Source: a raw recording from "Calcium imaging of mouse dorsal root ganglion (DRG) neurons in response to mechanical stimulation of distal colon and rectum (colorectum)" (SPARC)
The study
The authors keep mouse colorectum connected to its DRGs (T12 to S1) ex vivo in 32–34°C Krebs solution, and image whole ganglia while stimulating the colorectum mechanically (distension, mucosal shear), then chemically (acidic hypertonic solution, inflammatory soup), to find which neurons respond and where they lie.

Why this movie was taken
It is one of many recordings made to map responses by ganglion and stimulus. It shows the L5 DRG of a female, 16 weeks, zymosan group (treatment not detailed). VGLUT2 sensory neurons express GCaMP6f (brighter when calcium rises); widefield. The file name indicates mucosal shear, fluid flow along the colorectal lining (20–30 ml/min in the record); 'Lyr2' is probably a second focal layer. Top: fluorescence as deposited, reduced in size. Bottom: same field, aligned, rise over baseline relative to surroundings (black none, white 4%), lightly smoothed; it hides field-wide changes, and movement, focus shifts or debris can light it up. 175 frames, about 35 s (estimated from this mouse's other recordings), one in 12 kept, so brief events may be missed. Stimulus onset and scale are not recorded. The recording was not chosen for its content and may be uneventful.

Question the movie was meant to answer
Do any cells in this ganglion change calcium during mucosal shear, and if so which, when and where?

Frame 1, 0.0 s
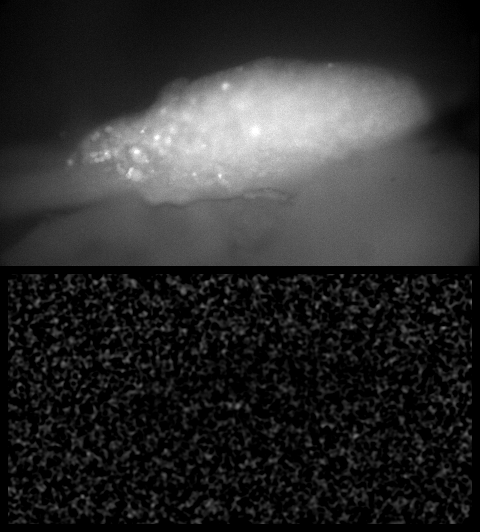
The L5 ganglion holds the cell bodies of sensory neurons, each sending one axon branch to the periphery and another to the spinal cord. When fluid shears the colorectal lining, mechanically gated channels in a sensitive ending should depolarize it, and the resulting spikes travel toward the cord. Spikes that invade the soma open voltage-gated calcium channels, and GCaMP6f reports the calcium entry as a quick rise that takes about 1–2 s to clear in this kind of preparation, longer if firing continues (PMC6513768). In that earlier study only 7 of 791 colorectal neurons in L5–S1 lay in L5, and all seven were high-threshold muscular afferents, a class that responds to noxious distension rather than shear. A silent L5 is therefore the likeliest outcome here.

At the start, the ganglion appears to be at rest. Individual somata stand out mainly at one tapered end, with a few scattered through the body; elsewhere, out-of-focus neurons merge into a haze. Bright cells need not be active: high indicator expression, raised resting calcium, autofluorescence or a position in focus would look the same. The rise-over-baseline map shows only fine speckle, no stronger over the ganglion than outside it, so no soma has a convincing calcium rise yet. Whether shear has begun is unknown.

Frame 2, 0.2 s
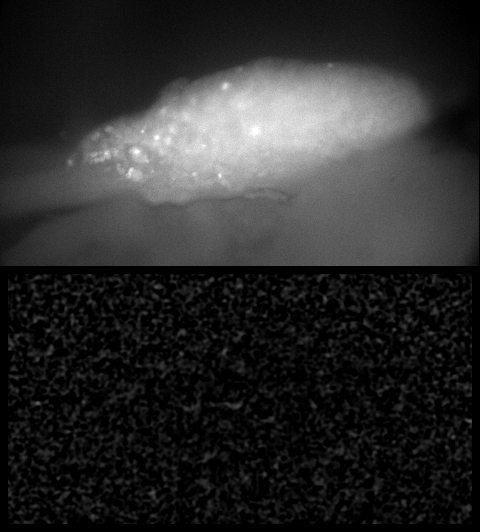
The ganglion's neurons still appear to be at rest, with no soma showing a clear calcium rise. The bright cells at the tapered end and the isolated ones in the body keep the same pattern and brightness, so their glow looks like a steady property, such as expression, resting calcium or focus, rather than firing.

The only structure in the rise map is a few thin, faint curved streaks in mid-ganglion, the clearest beside the brightest central soma. A firing neuron should fill in as a rounded, cell-sized patch as calcium enters across its membrane. These streaks are narrow and barely exceed the speckle, so slight tissue movement or focus drift is a likelier cause than activity.

A single spike usually lifts a soma's GCaMP6f by more than 3% in this kind of preparation and lasts well beyond this 0.2 s step (PMC6513768). Firing in a focused soma would probably have shown, while a weak transient or a deep cell hidden in the haze could be missed.

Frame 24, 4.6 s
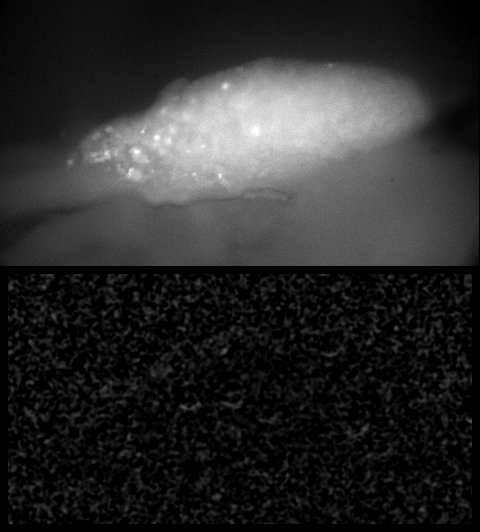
No neuron shows a convincing calcium rise over these 4.4 s. The bright somata at the tapered end and in the ganglion body keep the same brightness, which further supports a steady cause such as expression, resting calcium or focus. A cell firing in bursts would probably brighten and then fade over a second or two, and none does.

The two curved streaks in mid-ganglion stay in place throughout, with only small fluctuations and no clear onset or decay. Sustained firing could hold calcium up that long, but it should fill a rounded soma, whereas each streak only outlines the lower rim of a dark disc. A slight, lasting offset of an outlined feature, in the tissue or on the optics, is likelier. By 4.6 s a faint, diffuse band also follows the ganglion's upper margin near the tapered end; because it traces the border, small movement or focus drift probably explains it.

Either shear has not begun, or it drives no visible L5 soma strongly enough to detect. Rises much below about 2% and deep cells remain untested.

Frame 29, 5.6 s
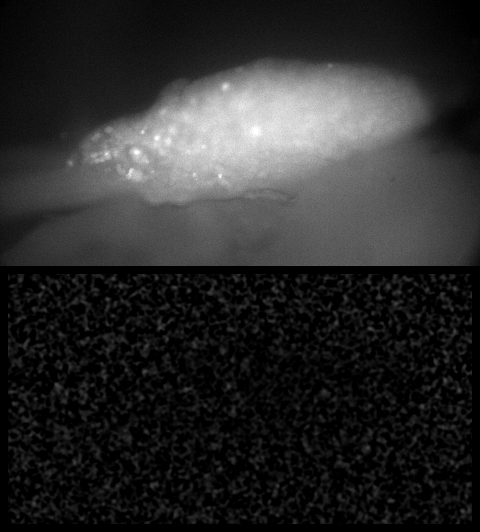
The ganglion's neurons still show no calcium rise, but the tissue itself jolts between about 5.4 and 5.6 s. It moves by less than a tenth of a small soma's width, most at the tapered end. The marks that might have been mistaken for activity change with it: the diffuse band along the upper margin fades by about 5.2 s, and the two mid-ganglion streaks hold until then, weaken together at 5.4 s and are lost from their lower rims by 5.6 s.

Their joint loss over about 0.4 s could resemble calcium being cleared after two neurons stop firing. However, neither streak ever filled a soma: at 5.2 s one is a thin crescent around a dark centre. Because both go as the tissue moves, and faint traces begin at the opposite, upper rims at 5.6 s, displacement explains them better than firing.

A sudden move could mean that flow has started and is tugging on the attached colorectum, though handling or perfusion could do the same. The bright somata keep their pattern, so any such onset has not excited them.

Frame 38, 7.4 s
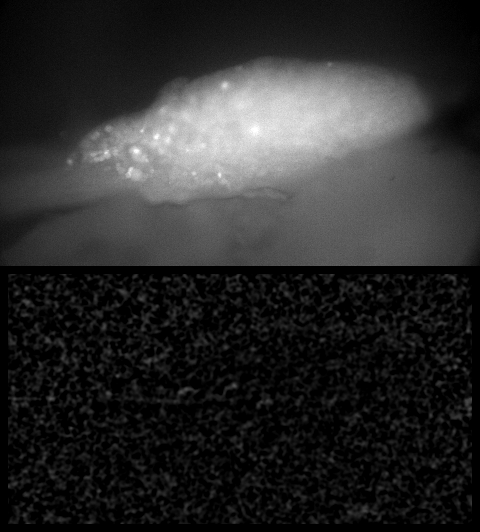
The ganglion's neurons remain quiet: the map's new marks do not look like calcium. Two thin, curved streaks appear in mid-ganglion by 5.8 s, fade, and strengthen again by 6.8–7.4 s. They are not the earlier streaks returned, because they outline the upper rims of the same dark discs whose lower rims were lit before 5.4 s. Neither fills a soma.

A faint straight line strengthens with them, running across the tapered half and on beyond the ganglion's edge, where there are no somata to fire. Meanwhile the ganglion jitters until about 6.6 s and then settles into a new, slightly shifted position. The line is probably a fixed camera feature displaced when the moving tissue was aligned, and the streaks are probably dust outlines exposed the same way.

The tapered end moves more than the ganglion body and several times more than the tissue fold below. That fits a pull passed along an attached nerve or root, perhaps from flow in the colorectum, though ordinary perfusion is possible. If shear has begun, no visible L5 neuron has responded detectably.

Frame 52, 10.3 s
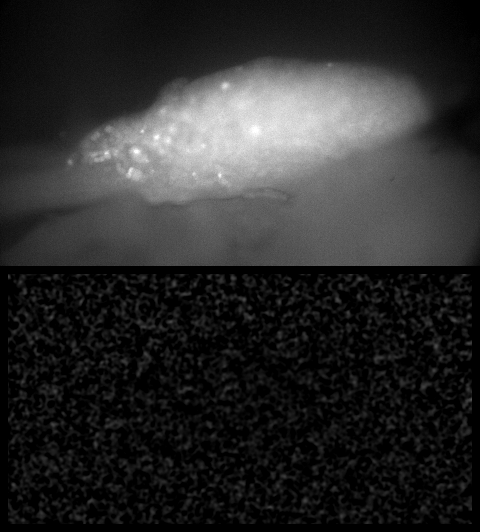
The L5 neurons remain quiet: over these 2.9 s no soma fills with a calcium rise, and the bright cells at the tapered end and in the ganglion body keep the same pattern. What changes is the tissue's position. The ganglion reaches its largest offset near 8 s and then eases most of the way back by 10.3 s, as a soft tissue would relax after a pull. The two mid-ganglion streaks stay on the upper rims and weaken as it relaxes, reaching little more than speckle level by 10.3 s. Marks that follow the tissue's position without becoming rounded cells again favour displacement over two neurons firing in step.

The speckle is well below the map's 4% ceiling, so a burst in a focused soma should stand out even though out-of-focus glow dilutes its signal. Shear may not have started, or the sensitive afferents may have their somata in other ganglia, at another depth here, or lack the indicator. This silence cannot separate those possibilities.

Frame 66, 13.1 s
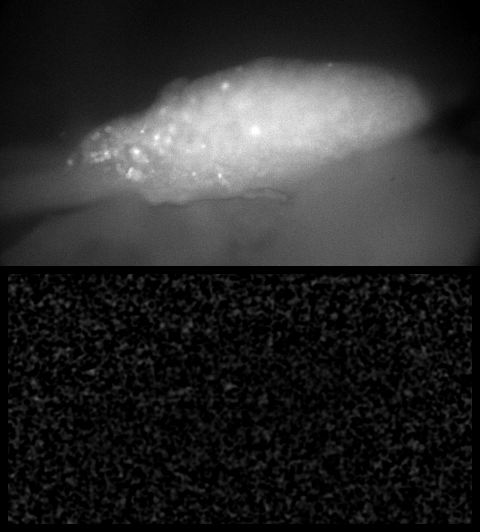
The L5 neurons stay quiet: no soma fills with a calcium rise in the sampled moments up to 13.1 s. The two mid-ganglion streaks persist faintly on the same upper rims without becoming rounded, while the ganglion, having relaxed, now holds almost still. A faint mark that lasts as long as a position is held fits a small remaining displacement better than firing. The tapered-end cells keep their sharpness, so they have not noticeably left focus and a calcium rise in them should still be readable.

The silence also bears on spontaneous activity. Mucosal afferents are normally silent at rest (PMC6288476), but in other work gut inflammation or injury can make DRG neurons more excitable, and some fire without a stimulus (PMC4602093). If zymosan sensitized afferents in this mouse, it has not produced detectable ongoing bursts in the focused L5 somata so far. Steady firing that began before the recording could be absorbed into the baseline, however, so sensitization itself is not excluded.

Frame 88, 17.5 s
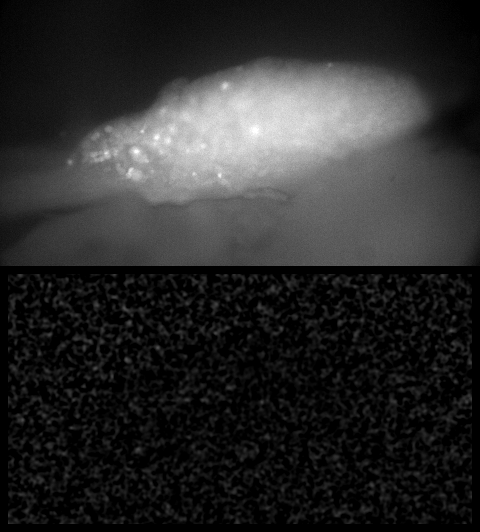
The L5 neurons stay quiet through the midpoint of the recording: no soma shows a calcium rise in the moments sampled up to 17.5 s. The faint upper-rim arcs in mid-ganglion waver just above the speckle throughout, again without filling into cells. A few small cells near the lower margin are slightly softer than at 13.1 s while their neighbours keep their brightness, so a slight focus change explains this better than falling calcium.

The kind of response matters here. In other work, mucosal afferents answer light stroking with only a brief burst of spikes (PMC6288476), so shear might evoke a short response at flow onset rather than a sustained one. Somatic GCaMP6f takes about 1–2 s to recover in this kind of preparation (PMC6513768), far longer than the 0.2 s between kept frames, so even a short burst should leave a trace across several of them. The silence therefore argues against both sustained firing and an onset burst in focused somata, unless the burst was weak or its cell lay out of focus.

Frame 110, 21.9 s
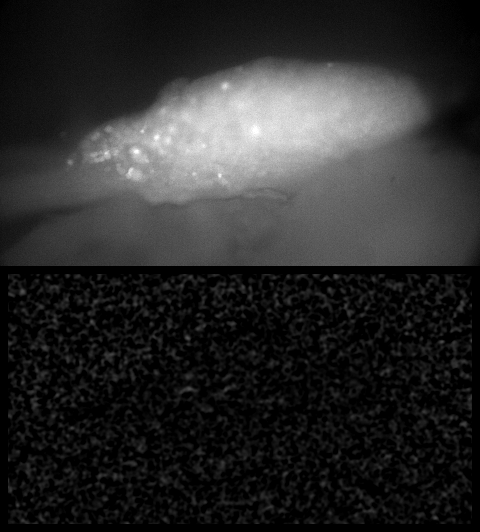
The L5 neurons remain quiet from 17.5 to 21.9 s: the bright somata at the tapered end and in the ganglion body keep their pattern, and none fills with a calcium rise. The thin arc at a familiar mid-ganglion site strengthens near 18.5 s, fades toward 19.5 s and is stronger again by 20.3 s, with its partner faint beside it. Neither rounds into a cell, so slight displacement still fits better than firing.

Who these cells are probably matters. In mice, L5 mainly serves the hindlimb, and VGLUT2 marks most DRG sensory neurons, so most labelled somata here are probably skin or muscle afferents with no ending in the colorectum. Their silence would be expected even during effective shear. It says little about the few colorectal neurons this ganglion may hold, which in earlier recordings answered noxious distension but not shear (PMC6513768). It does suggest that the tissue movements are not themselves exciting many focused neurons.

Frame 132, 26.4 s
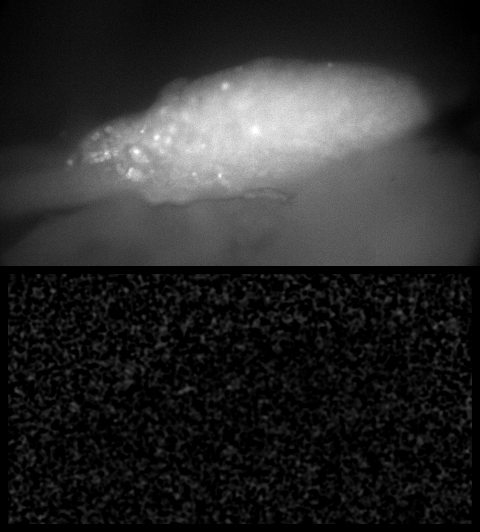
The L5 neurons remain quiet from 21.9 to 26.4 s: the bright somata keep their pattern, and none fills with a calcium rise. The mid-ganglion arcs waver just above speckle level on their upper rims, the clearer one still present at 26.4 s. A slight diffuse patch near the upper margin of the tapered end at 26.4 s barely exceeds the speckle and has no cell outline, so it does not count as a response.

A silent soma is not quite proof of a silent peripheral axon. A spike from the colorectum passes a T-junction, where the stem axon branches toward the cell body, and conduction can fail there, mostly during rapid firing. A modelling study, in line with recordings it cites, found that a spike failing at the T-junction enters neither the stem axon nor the central branch (PMC4686302). Such failure would therefore hide spikes in the nerve, but those spikes would mostly not reach the cord either. Complete failure throughout a sustained discharge seems unlikely, so little or no afferent drive remains the simpler explanation for the focused cells.

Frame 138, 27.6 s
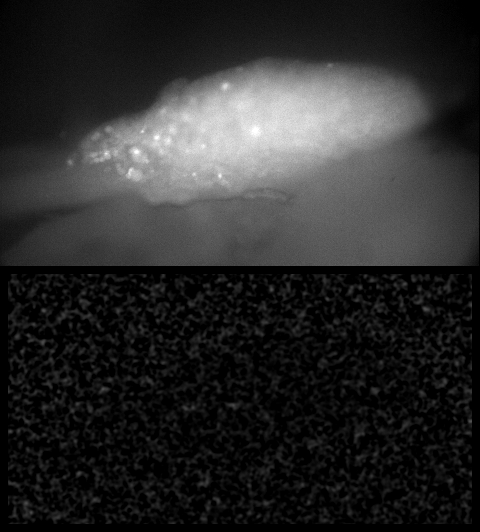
The L5 neurons stay quiet: no soma fills with calcium, and the bright cells keep their pattern. What changes is the tissue's position, which jumps between about 27.2 and 27.4 s, and the pair of mid-ganglion arcs with it. One arc sharpens into a crescent around a dark centre from 26.6 s, its partner beside it by 26.8–27.0 s; both weaken at 27.2 s and are nearly gone by 27.4 s. Losing almost all of the signal in about 0.4 s is fast for calcium clearance in a sensory soma. By 27.6 s faint smears lie just below both sites, on the lower rims that were lit before 5.4 s. A reversed displacement of two outlined features would produce that, and firing would not, so these are probably fixed optical marks exposed when the moving tissue was aligned, rather than cells.

The displacement that began with the jolt at 5.4–5.6 s thus ends here. Another shear recording of this ganglion shows the same switch at about 5.0 and 27.2 s, so these moments probably mark flow starting and stopping. If so, about 22 s of shear has passed without a detectable response in a focused L5 soma.

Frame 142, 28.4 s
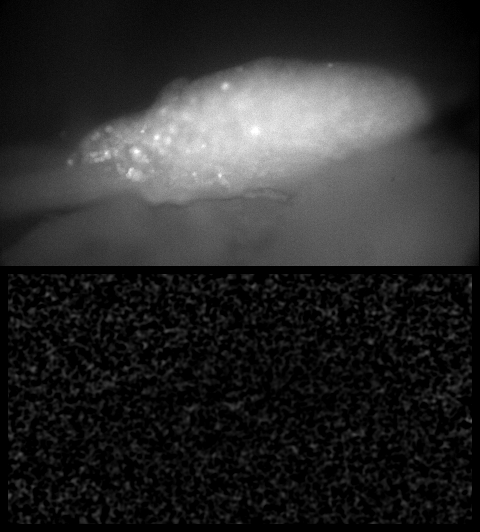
The L5 neurons stay quiet through 28.4 s: no soma fills with a calcium rise, and the bright cells at the tapered end and in the ganglion body keep their arrangement. The two faint smears that appeared just below the mid-ganglion arc sites persist as shallow, upturned arcs and hold steady to 28.4 s. Because they stay paired and lie on the opposite side from the earlier crescents, they strengthen the 27.6 s reading of a reversed displacement. Two neurons firing together would be expected to brighten across their cell bodies, not to swap which edge is lit.

A few small somata near the lower margin soften slightly while the tapered-end cells keep their sharpness, so part of the ganglion has probably moved a little in depth. Calcium changes would not need to follow such a gradient. If flow has just stopped, no focused cell marks the change with an off-response.

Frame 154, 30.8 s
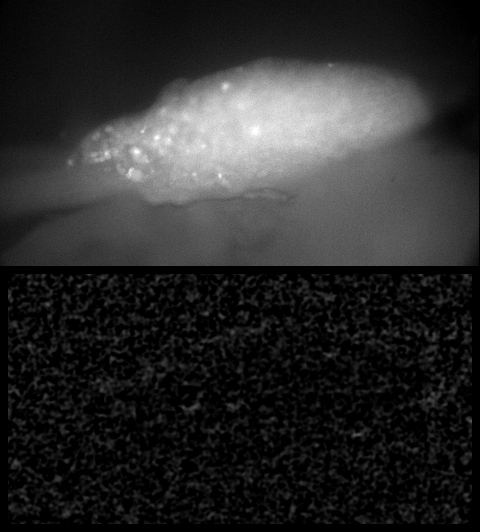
The L5 neurons stay quiet from 28.4 to 30.8 s: no soma fills with a calcium rise, and the bright cells keep their pattern. The upturned arcs below the two mid-ganglion sites persist, and one sharpens into a thin crescent by 30.0–30.4 s before softening. A signal held for over two seconds could suggest a slowly adapting afferent firing under steady shear, but calcium spreads through a soma well within that time, so a lit rim alone fits a maintained displacement better.

Other short streaks now argue the same way. One comes and goes in the ganglion's broad half from about 29.2 s, and another appears at 29.6 and 30.8 s apparently just beyond the lower margin, where no L5 somata should lie. Similar marks inside and outside the ganglion favour shifted optical features or slight tissue motion over scattered neurons being recruited. Any shear under way still evokes no detectable somatic response.

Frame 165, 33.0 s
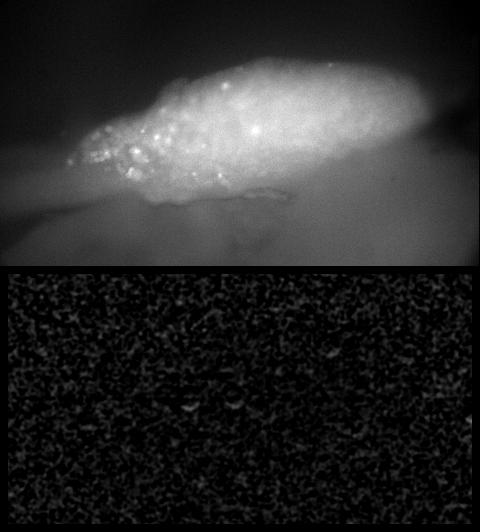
The L5 neurons stay quiet from 30.8 to 33.0 s: no soma fills with a calcium rise, and the bright cells keep their pattern. The ganglion shakes slightly between about 32.2 and 32.8 s, mainly at its tapered end, and settles in a slightly different position. The two mid-ganglion arcs waver together and at 33.0 s are matching thin crescents, both lit along the same lower rim, as one shared displacement would produce. A diffuse patch near the upper margin of the tapered end comes and goes at speckle level, without a cell outline.

Paired signals deserve one biological alternative. In mouse colitis, gap-junction coupling through the satellite glia around DRG somata increases, and dye coupling between neurons rises from 0.7% to about 12% (PMC4602093), which could let neighbours excite one another. Zymosan could in principle promote this, but coupled neurons usually lie close together and should brighten across the soma. These two sites are well separated and show only rims, so coupling is unlikely. There is still no detectable response in the focused somata.

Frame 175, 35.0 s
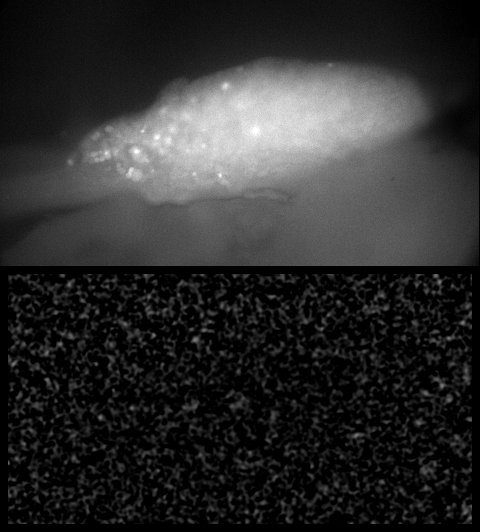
The L5 neurons end the recording with one candidate calcium rise, a small spot among the bright somata of the tapered end. It emerges from about 33 s, grows until about 34.2–34.4 s and is still raised at 35.0 s, roughly 5% above its surroundings at its centre. It exceeds the speckle clearly. Unlike the arcs it is compact and has no darkened opposite edge, and it grows while the tissue holds still after the earlier shake, so sideways movement explains it poorly. The rise over about a second is slow for a single spike but would suit a train whose calcium adds up. However, the spot is narrower than most neighbouring somata, and a fleck of debris or a local depth change could brighten the same place. It remains a candidate, and if it is firing its decay falls after the end of the recording.

The paired arcs persist beside a few short dashes. The stronger speckle at 35.0 s extends beyond the ganglion, so it is noise rather than widespread recruitment.

If the tissue displacement at 5.4–27.4 s marks the flow, this spot arises more than 5 s after it ended and is probably not a direct shear response. Overall, no other focused soma shows a clear rise. That fits the scarcity of shear-sensitive afferents in L5, but unseen depths, weak firing and any zymosan effect remain unresolved.

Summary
Sensory neurons in the L5 DRG send one axon branch to the periphery and another to the spinal cord. In a colorectal afferent, mucosal shear should open mechanically gated channels in the ending. Spikes that invade the soma then admit calcium, and GCaMP6f should fill that soma with a quick rise that clears over about 1–2 s (PMC6513768).

No focused soma clearly did this during the first 33 s. The bright cells at the tapered end and in the ganglion body kept their pattern, so their glow probably reflects expression, resting calcium, autofluorescence or focus. The main event was mechanical: the ganglion jolted at about 5.4–5.6 s, moving most at its tapered end, and jumped again at about 27.2–27.4 s. Paired mid-ganglion arcs lit the lower rims of dark discs until 5.4 s, the upper rims between the two jumps, and the lower rims again afterwards. They never filled a cell and are best read as dust outlines exposed by tissue movement. From about 33 s one small spot at the tapered end brightened by roughly 5% and was still raised at 35.0 s.

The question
The movie answers this only partly. No cell shows a convincing calcium change that can be tied to shear. The frames at 0.0, 17.5 and 28.4 s show the same bright somata and no soma-shaped rise; those at 5.2, 7.4 and 30.0–30.4 s show the arcs on alternating rims.

Shear onset is not recorded, but another shear recording of the same ganglion switches position at nearly the same times (about 5.0 and 27.2 s). The displacement therefore probably marks about 22 s of flow. Across 136 focused somata, rises of about 3% would usually have been detected, so firing in them during that window is unlikely. Smaller rises, deep cells and firing already in the baseline remain possible. The late spot, clearest at 34.2–34.4 s, is a candidate calcium rise in one small cell, but it begins more than 5 s after the probable end of flow.

Silence is what earlier work predicts: of 791 colorectal neurons mapped in L5–S1, only 7 lay in L5, and all were high-threshold muscular afferents, which answer noxious distension rather than shear (PMC6513768).

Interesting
1. Small somata at the tapered end stay bright without fluctuating. They could have high GCaMP expression, or raised resting calcium from stress or injury; better focus there could also explain it. The steadiness is fairly certain, the cause is not. A focal stack, a viability dye and high-potassium depolarization would help separate these.

2. The spot from about 33 s to the end might be a train of spikes in one small neuron, perhaps spontaneous. Confidence is moderate that the brightening is real and low that it is calcium, because the spot is narrower than most neighbouring somata, its decay is not recorded, and debris or a local depth change could mimic it. The full-frame-rate recording, a longer record after flow stops, and an adjacent focal plane would test whether a whole soma rises and decays.

3. Focused somata show no clear ongoing bursts before 33 s, although the mouse is in the zymosan group. In other work zymosan leaves fewer mechanically insensitive colorectal afferents and more high-threshold ones (PMC6288476), a change that shear may not reveal. Confidence is moderate for the lack of strong bursts and low for any zymosan inference. Noxious distension of the same ganglion in treated and control mice, with colorectal neurons identified by retrograde tracing, would test this better.

